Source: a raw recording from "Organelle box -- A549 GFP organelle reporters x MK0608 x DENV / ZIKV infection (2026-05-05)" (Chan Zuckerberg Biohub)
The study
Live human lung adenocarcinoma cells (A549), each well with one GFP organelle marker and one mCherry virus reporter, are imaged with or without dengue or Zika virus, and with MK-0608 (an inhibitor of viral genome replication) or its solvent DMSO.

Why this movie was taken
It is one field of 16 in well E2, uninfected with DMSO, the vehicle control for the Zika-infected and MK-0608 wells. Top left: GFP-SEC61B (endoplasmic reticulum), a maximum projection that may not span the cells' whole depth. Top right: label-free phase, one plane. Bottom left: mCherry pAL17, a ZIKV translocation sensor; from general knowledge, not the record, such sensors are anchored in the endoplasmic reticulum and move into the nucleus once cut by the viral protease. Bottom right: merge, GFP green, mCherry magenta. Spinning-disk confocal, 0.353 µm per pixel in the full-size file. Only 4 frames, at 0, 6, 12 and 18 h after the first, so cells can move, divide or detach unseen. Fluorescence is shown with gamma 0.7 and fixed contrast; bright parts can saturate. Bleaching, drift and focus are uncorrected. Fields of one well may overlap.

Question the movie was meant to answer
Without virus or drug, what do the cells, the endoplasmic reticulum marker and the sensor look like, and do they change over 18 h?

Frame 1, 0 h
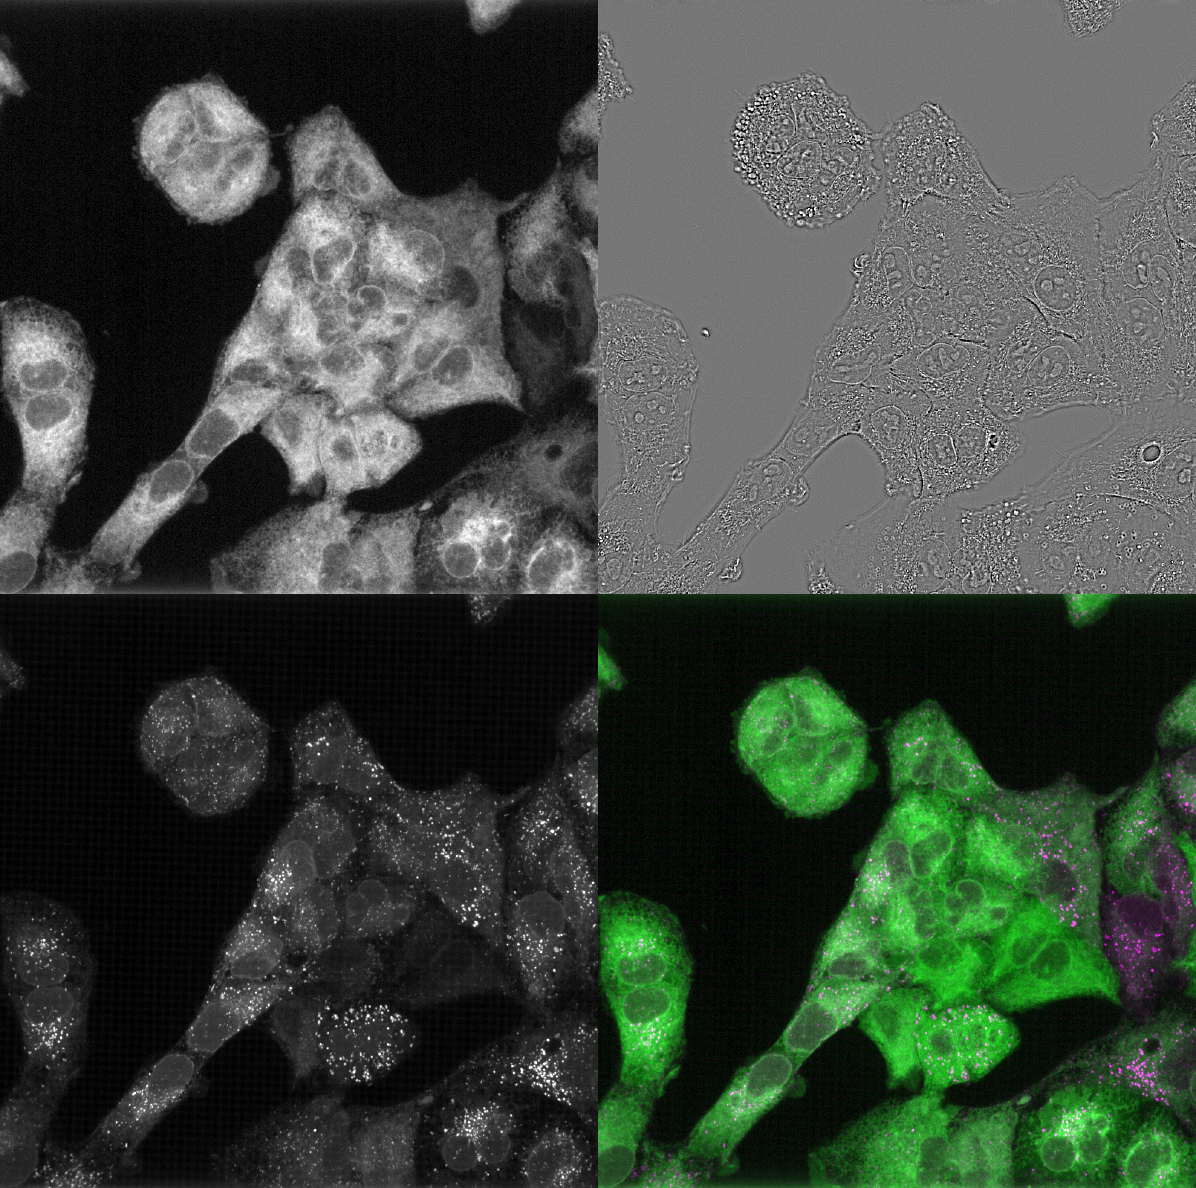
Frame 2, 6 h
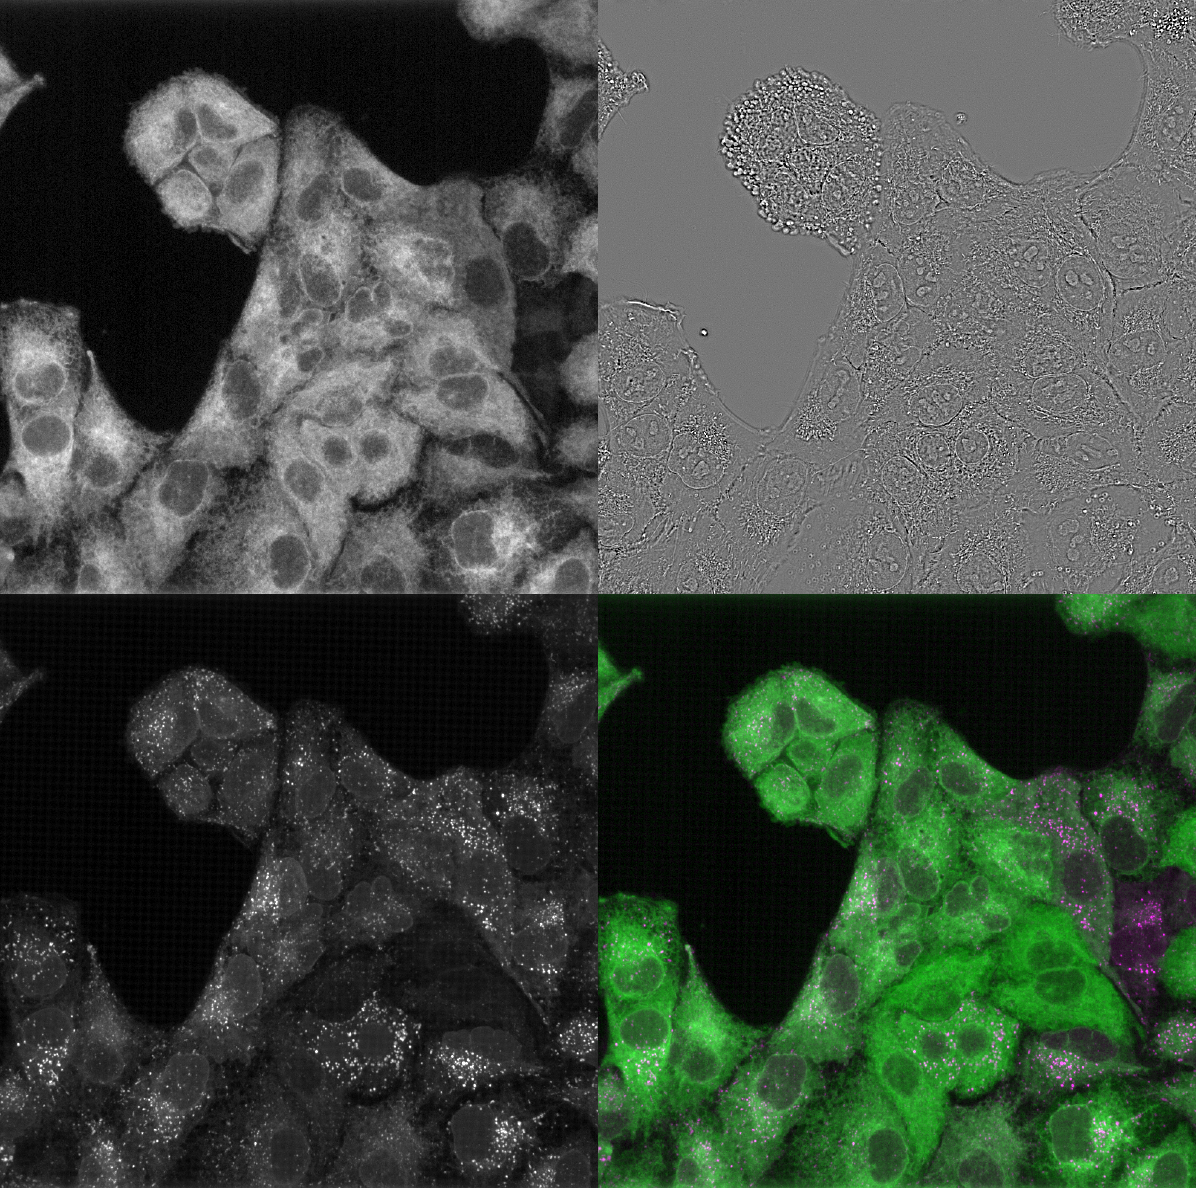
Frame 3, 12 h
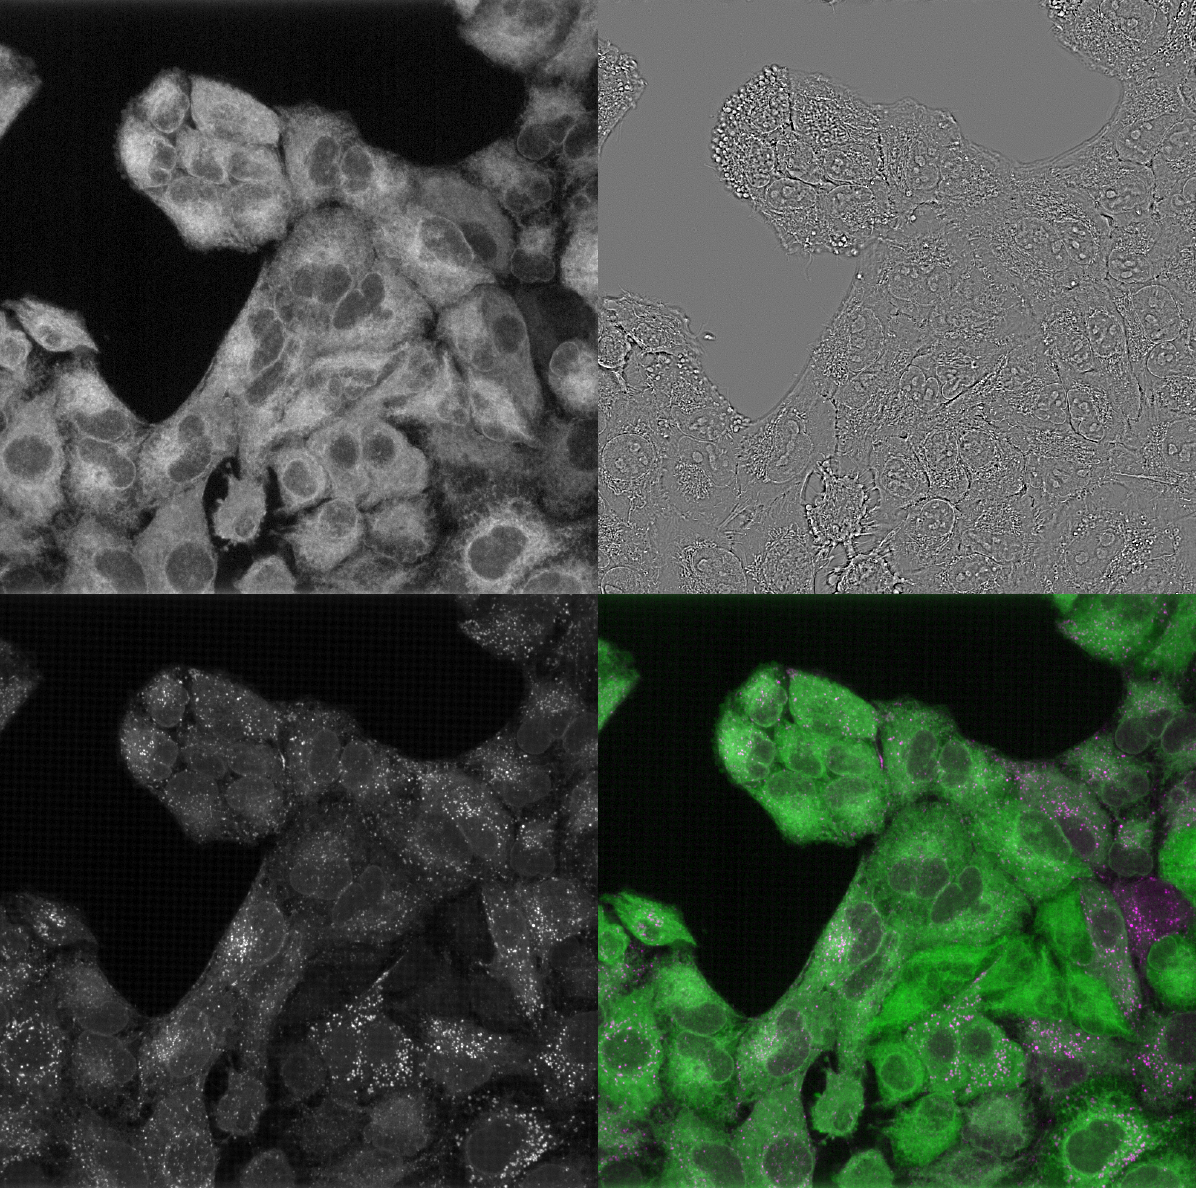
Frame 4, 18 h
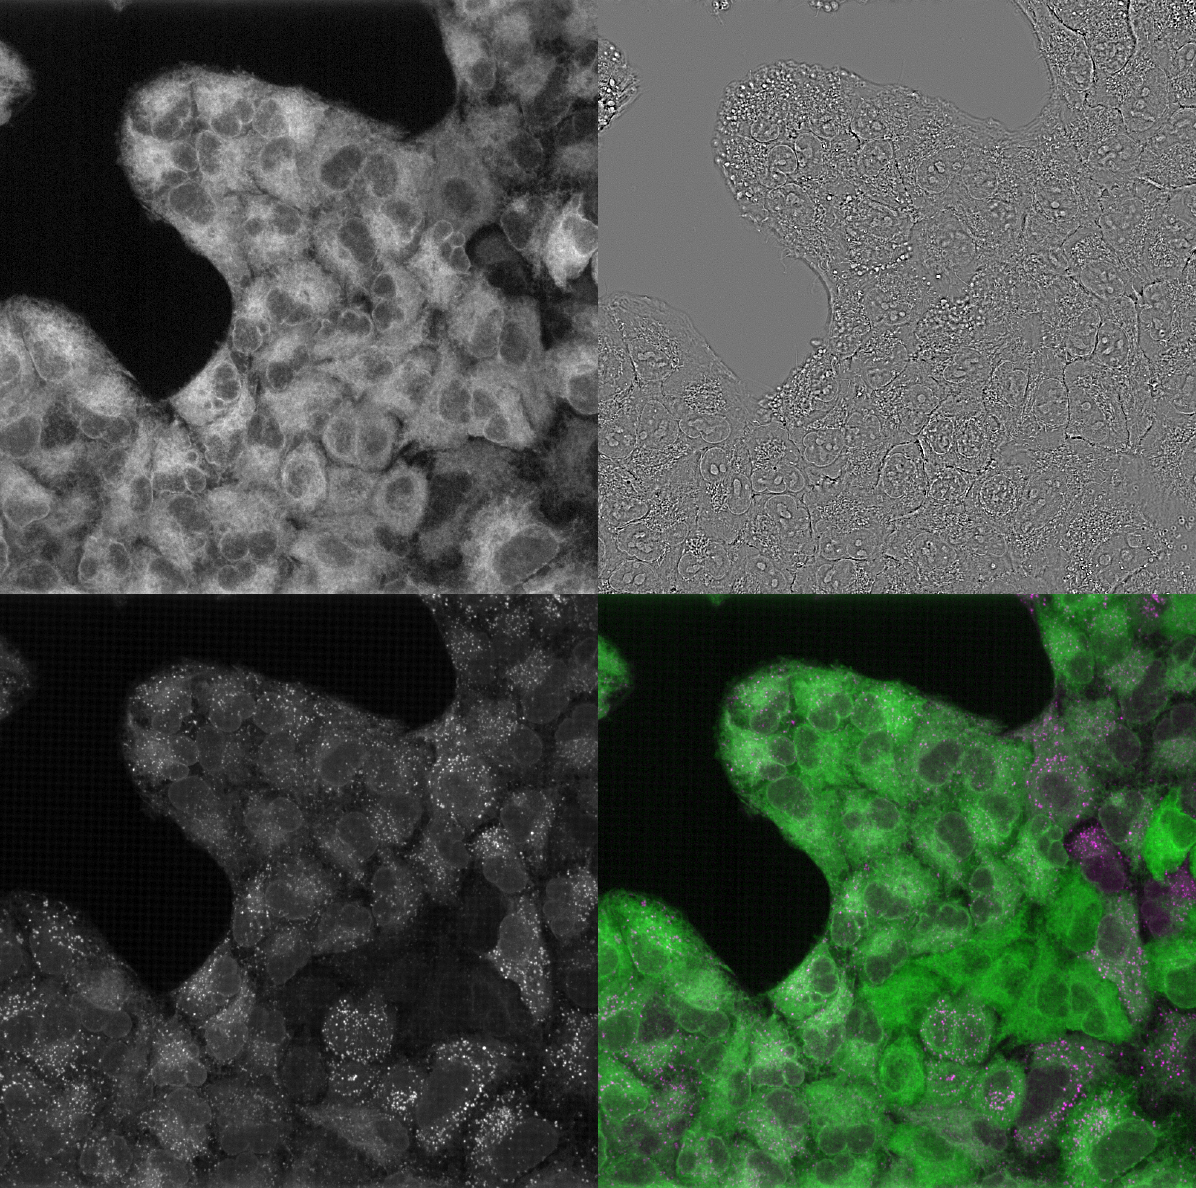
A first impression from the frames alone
An uninfected cell gathers SEC61B into bright patches beside its nuclei. At 0 h this cell holds irregular patches of SEC61B around clustered nuclei, much brighter than its reticular cytoplasm. At 6 h what is probably the same cell has a bright mass beside one large nucleus, and at 12-18 h a cell there still has a strong rim and juxtanuclear signal. Nuclei did not fill with mCherry. The notes contrast infected juxtanuclear masses with this control, so this cell qualifies that contrast: bright juxtanuclear ER alone may not identify infection. ER sheets stacked in a nuclear cleft, reporter-driven organised ER, or simple thickness in projection could each cause it. Identity across the 6 h gaps is probable, not certain.

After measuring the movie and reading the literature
Uninfected cells also crowd ER beside the nucleus
One uninfected cell has a bright, mesh-like cloud of endoplasmic reticulum beside its nucleus for the first 6 hours; similar clouds occur in the other uninfected fields, and they lack the smooth, sharp-edged, brighter look of many masses in the Zika wells.

The endoplasmic reticulum (ER) of a spread cell is thick and dense around the nucleus and thin at the edge. Does one uninfected cell depart from this?

First, what could not be tested: there is no z-stack and no marker of lysosomes, Golgi or centrosome, so a maximum projection of a thick region could produce the brightness. The cause is inferred.

What is seen is mild. Bright SEC61B masses are present in 2 of 4 frames: between nuclear lobes at 0 h, beside one large nucleus at 6 h. The 0 h peak is at the 96th percentile of 209 uninfected patches, but its contrast with its surroundings only at the 78th; at 12 and 18 h the peak is near the 21st percentile. Saturation is negligible and the steady field median argues against uniform bleaching. Identity from 0 to 6 h is doubtful.

The mass shares its place with mCherry puncta and phase granules. Across uninfected fields, puncta are denser inside bright SEC61B patches than around them in 178 of 209, the reverse in 28. Similar clouds appear in 3 of 3 other uninfected movies, but only 8 of 24 sampled detections are clear clouds; the others are thick, rounded or bright cells. A normal juxtanuclear ER and organelle cluster, helped by thickness, fits best. Organised ER driven by the reporter is unlikely, as borders are diffuse and meshy.

The first reader's caution holds: juxtanuclear brightness alone does not show infection. At 0 h the two Zika fields match controls (contrast above 2.3 in 1 of 34 patches against 5 of 59; AUC 0.46). Later they part: 19 of 54 against 5 of 61 at 6 h, 39 of 75 against 3 of 43 at 12 h, 48 of 80 against 2 of 46 at 18 h, with AUC for contrast 0.84, 0.80, 0.84 and for edge sharpness 0.78, 0.79, 0.87. Many late Zika masses are smooth, sharp bodies. But 32 of 80 Zika patches at 18 h overlap the control range of contrast. Patches recur between frames, each condition is one well, and well effects cannot be excluded.

I had suspected that Zika masses exclude the puncta. They do not: 45 of 68 compact masses remain enriched. Only a weaker enrichment is left, and dimming of puncta may explain it.

The record has no results and no paper was found. The nearest opened paper shows taller, denser central ER in mock Sec61beta-GFP cells and a denser matrix with Zika; another uses uninfected perinuclear regions as its control, 26.7% against 50.9% of cell ER. The finding is ordinary: a useful caution, not new biology.

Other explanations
1. Thickness in projection alone: about 15%, and likely a contributor to the leading account. For: it fades as the cell changes shape; many uninfected detections are thick or rounded cells. Against: separate patches and mesh within the mass, tucked in nuclear clefts. Not testable without z.
2. Reporter-driven organised smooth ER: about 4%. Against: diffuse meshy borders, no whorl or smooth body, fades by 12 h. Needs electron microscopy.
3. ER stress compartment, or recovery after an abnormal division (multi-lobed at 0 h): about 4%. Untested; 6 h gaps hide division.
4. Unrecognised infection: about 1%. Against: 0 of 4 frames with nuclear mCherry, no sharpening by 18 h, uninfected well.
5. Saturation, display, bleaching or focus: under 1% for 0-6 h.

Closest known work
Nearest: PMC7708840 (opened at passages). In U87 cells with Sec61beta-GFP, central ER is taller (mean max 1.8 against 0.95 um) and denser than peripheral ER, and Zika makes part of the central ER denser than the central ER of mock cells. Covers the uninfected mass, its thickness and the infected contrast. Differs: fixed cells, STED, U87. Left as new here: the live A549 time course only.
PMC10754076 (opened at passages): perinuclear 'similar regions' in uninfected cells hold 26.7% of ER against 50.9% in Zika compartments, at equal area (about 22%). Differs: other ER reporter, super-resolution.
PMC10505911 (opened at passages): dense perinuclear ER with an endolysosome cloud kept by RNF26 and vimentin, U2OS. Vesicles identified there, not here.
PMC4930482 (abstract only): RNF26 organises the perinuclear vesicle cloud.
PMC9640912 (opened at passages): live dengue sensor and ER marker; perinuclear ER rises with infection, not in mock.
PMC9120458 (opened at passages): Climp-63-dependent perinuclear ER accumulation in uninfected migrating fibroblasts.
PMC3931630 (opened at passages): full-length mCherry released from a lysosomal fusion; only a lead for the puncta.
PMC2737311, PMC8430881 (abstracts only): organised smooth ER, the rival.

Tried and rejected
Puncta exclusion from Zika masses, suggested by three chosen cells, failed the paired test: 45 of 68 compact masses are enriched, 22 depleted.
A first detector marked frame edges and borders of low-GFP cells; a second marked whole bright cells. The third uses local and field criteria and finds visible Zika masses, but only 8 of 24 sampled uninfected detections are clear clouds, so its counts are not counts of clouds. Its high-contrast uninfected hits (15 of 209 above 2.3) include rounded or blebbing cells (montage panels 7, 17).
Fine texture was no use as a separator, since it rises in Zika patches despite their smooth look. Contrast does not separate Zika from control at 0 h (AUC 0.46).

